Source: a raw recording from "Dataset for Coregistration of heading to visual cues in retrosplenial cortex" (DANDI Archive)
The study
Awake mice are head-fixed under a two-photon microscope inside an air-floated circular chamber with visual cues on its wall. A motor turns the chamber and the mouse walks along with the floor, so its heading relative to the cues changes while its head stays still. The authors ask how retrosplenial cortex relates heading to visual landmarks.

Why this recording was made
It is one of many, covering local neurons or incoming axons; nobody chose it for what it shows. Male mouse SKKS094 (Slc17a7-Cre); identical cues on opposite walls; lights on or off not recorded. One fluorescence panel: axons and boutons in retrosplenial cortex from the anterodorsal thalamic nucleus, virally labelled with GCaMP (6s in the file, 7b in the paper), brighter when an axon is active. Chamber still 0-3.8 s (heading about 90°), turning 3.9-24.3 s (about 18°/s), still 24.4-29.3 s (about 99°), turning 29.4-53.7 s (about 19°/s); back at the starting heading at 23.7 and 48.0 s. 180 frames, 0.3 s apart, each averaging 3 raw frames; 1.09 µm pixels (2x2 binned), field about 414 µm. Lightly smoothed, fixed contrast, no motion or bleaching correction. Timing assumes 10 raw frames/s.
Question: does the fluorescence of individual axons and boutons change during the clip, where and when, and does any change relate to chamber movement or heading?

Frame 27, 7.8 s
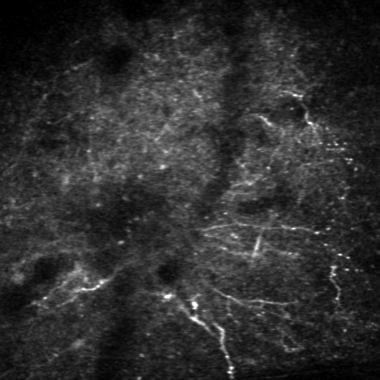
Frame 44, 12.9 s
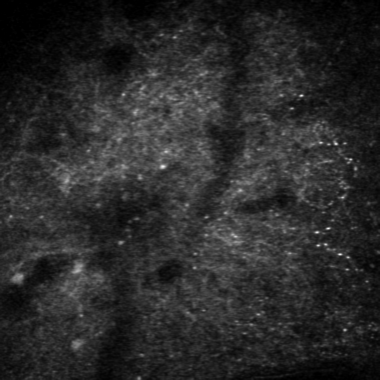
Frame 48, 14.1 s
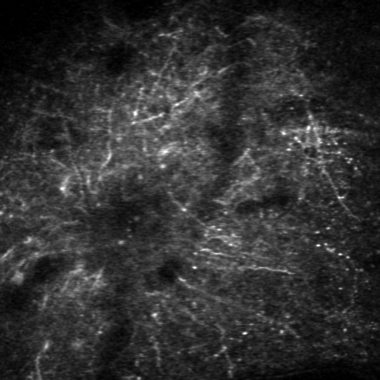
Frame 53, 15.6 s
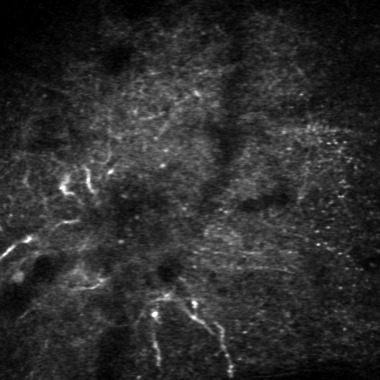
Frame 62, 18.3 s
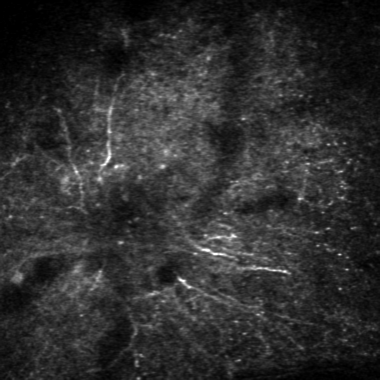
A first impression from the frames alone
Axon-to-axon timing is partly kept while heading is not: the beaded axon and a remote bouton row tend to fire close together. Frames: the beaded axon fires near 7.8, 15.0, 20.7, 33.3 and 44.1 s at scattered headings, each time with its partner. The distant bouton row is bright with it at 33.6 and 44.4 s, in the surge just before it at 14.1 s, and about a second before its weak bout at 20.7 s, so four of five bouts have the row nearby in time. Established: in a head-direction network, cells keep their relations to each other even when the whole signal drifts from the world. Inference: kept relations with lost heading would point to a drifting internal heading rather than untuned firing. Shared arousal bursts could also produce it, and the number of events is small.

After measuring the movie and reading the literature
Two axon signals sometimes fire close together
In one clip from one mouse, a bright beaded nerve fibre and a distant row of fibre swellings began brightening within about 1.5 seconds of each other in four of the fibre's five bursts, but which came first changed, and the tests do not show that they belong to a drifting internal compass.

Three things stand against the proposed drifting compass. The order of the two axons flips, ordered lags are not carried from turn to turn, and a ring fit was not possible with so few events. Lighting, which decides whether drift is expected, is unrecorded.

If a compass drifts, each thalamic axon loses its fixed heading but keeps its place relative to the others. The first reader saw this in a beaded axon, its partner and a distant bouton row.

The events are real. The axon has five bouts (onsets 7.2, 14.3, 20.5, 32.4, 43.2 s) at unrelated headings, though five events test this weakly. The partner follows it at 0.97 with zero lag, so it is probably a branch and says nothing about network relations.

That leaves one pair in one movie. The row starts within 1.5 s of four of five bouts (shift p 0.013, or 0.04 with its weak rises), and coupling survives removal of the global signal, two population components and the 14 s surge. This argues against my simpler account of field-wide bursts. But the pair was picked by eye, 4-7% of about 149 units match as well, and coupling is 0.13 in turn 1 against 0.57 in turn 2. The row leads in turn 1. In turn 2 it clearly follows at 44 s; at 33 s the order is within about a frame or two.

Across 147 units, turn-1 pair correlations predict turn-2 ones weakly (r 0.059, p 0.0025), but not after removing one component (p 0.14) or merging units above r 0.5, the source's duplicate criterion (p 0.20). Against this reading, split-unit coherence exceeds its null and removing three components leaves marginal effects. A simulated ring was found in 75% of runs at 30% of units, only 8% at 15%.

Nor is heading simply lost: matched-heading profiles agree weakly between turns (r 0.097, p 0.002 and 0.017), although another test was not significant.

Three of three other segmented movies carry pair structure between halves, which does not separate drift from tuning, bursts or branches. The pair could not be found in the sibling of the same patch.

Three-frame averaging limits timing to 0.3 s and slow calcium decay broadens overlap; shifts of the same traces control for decay, but neither can create the missed bout or the 1.4 s lead (inference). The 54 s excerpt, with two turns, is the main weakness.

Kept relations during drift are known (PMC9770022; PMC10932540). New here is only one loosely coupled pair, cause untested.

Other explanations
1. Drifting internal heading with kept cell-to-cell relations (about 12%). For: pair coupling not removed by global regression, split-unit coherence. Against: order flips, ordered lags not kept, pair preservation not robust; heading partly kept (rival 2). Power: simulated rings of 15%, 30% and 60% of units were detected in 8%, 75% and 100% of 12 runs each, so a small ring is not excluded.

2. Weak ordinary heading tuning across units, these two axons aside (about 18%). For: matched-heading unit profiles agree between turns with onsets dropped (r 0.097, p 0.002 individual shifts, 0.017 joint shift); profile peaks near zero offset (0.114 against -0.16 near 200-220 deg). Against: a population similarity test with onsets dropped gave rank 0.17-0.20, not significant; the two named axons are untuned over 4-5 events.

3. Field-wide arousal bursts (about 10%). For: surge at 14 s; loss of population pair structure with one component removed. Against: the pair survives that removal.

4. Row and axon as branches of one neuron (under 5%). Against: r about 0.5, missed bout, variable lag; true branches reach 0.97 at zero lag.

5. Labelled local neurons (about 10%, combinable). For: several bright cell-sized round bodies in the same patch in the sibling movie. Untested for this axon.

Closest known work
Nearest: PMC9770022 (opened, passages): rat ADN head-direction cells during rotation, including head-fixed; firing can lose direction specificity while six co-recorded pairs in Experiment 2 stay coherent except when blindfolded and rotated (near-significant). Same idea; differs in species and spikes, with light controlled. Left as new here: only that one pair of axons in retrosplenial cortex was loosely coupled in one clip, which does not establish the idea.
PMC10932540 (opened, passages): mouse ADn pairs keep preferred-direction differences after cue rotation, and ADn and RSC drift together in darkness. Same principle, far stronger data; no axon imaging.
PMC10060160 (opened, passages): calcium imaging of mouse thalamic HD populations during drift and reset, with a gain dimension; decoded heading, unlike here.
PMC10082791 (source, opened): coherent remapping in RSC cell bodies and pooled ADN axon tuning; not pair timing in axons.

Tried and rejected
State-similarity maps: states recur at scattered headings, but large branching axons dominate the pixels, so not used as evidence. Pair structure on unmerged units: positive (r 0.043-0.085; p from below 0.003 to 0.023) but not robust to merging likely branches or removing one component; a repeat of the merged test gave r 0.000, p 0.50. Field-wide bursts as the explanation of the pair: rejected as sufficient, since coupling survives. Finding the pair in the sibling: masks not coherent. Full ring fit: not run.

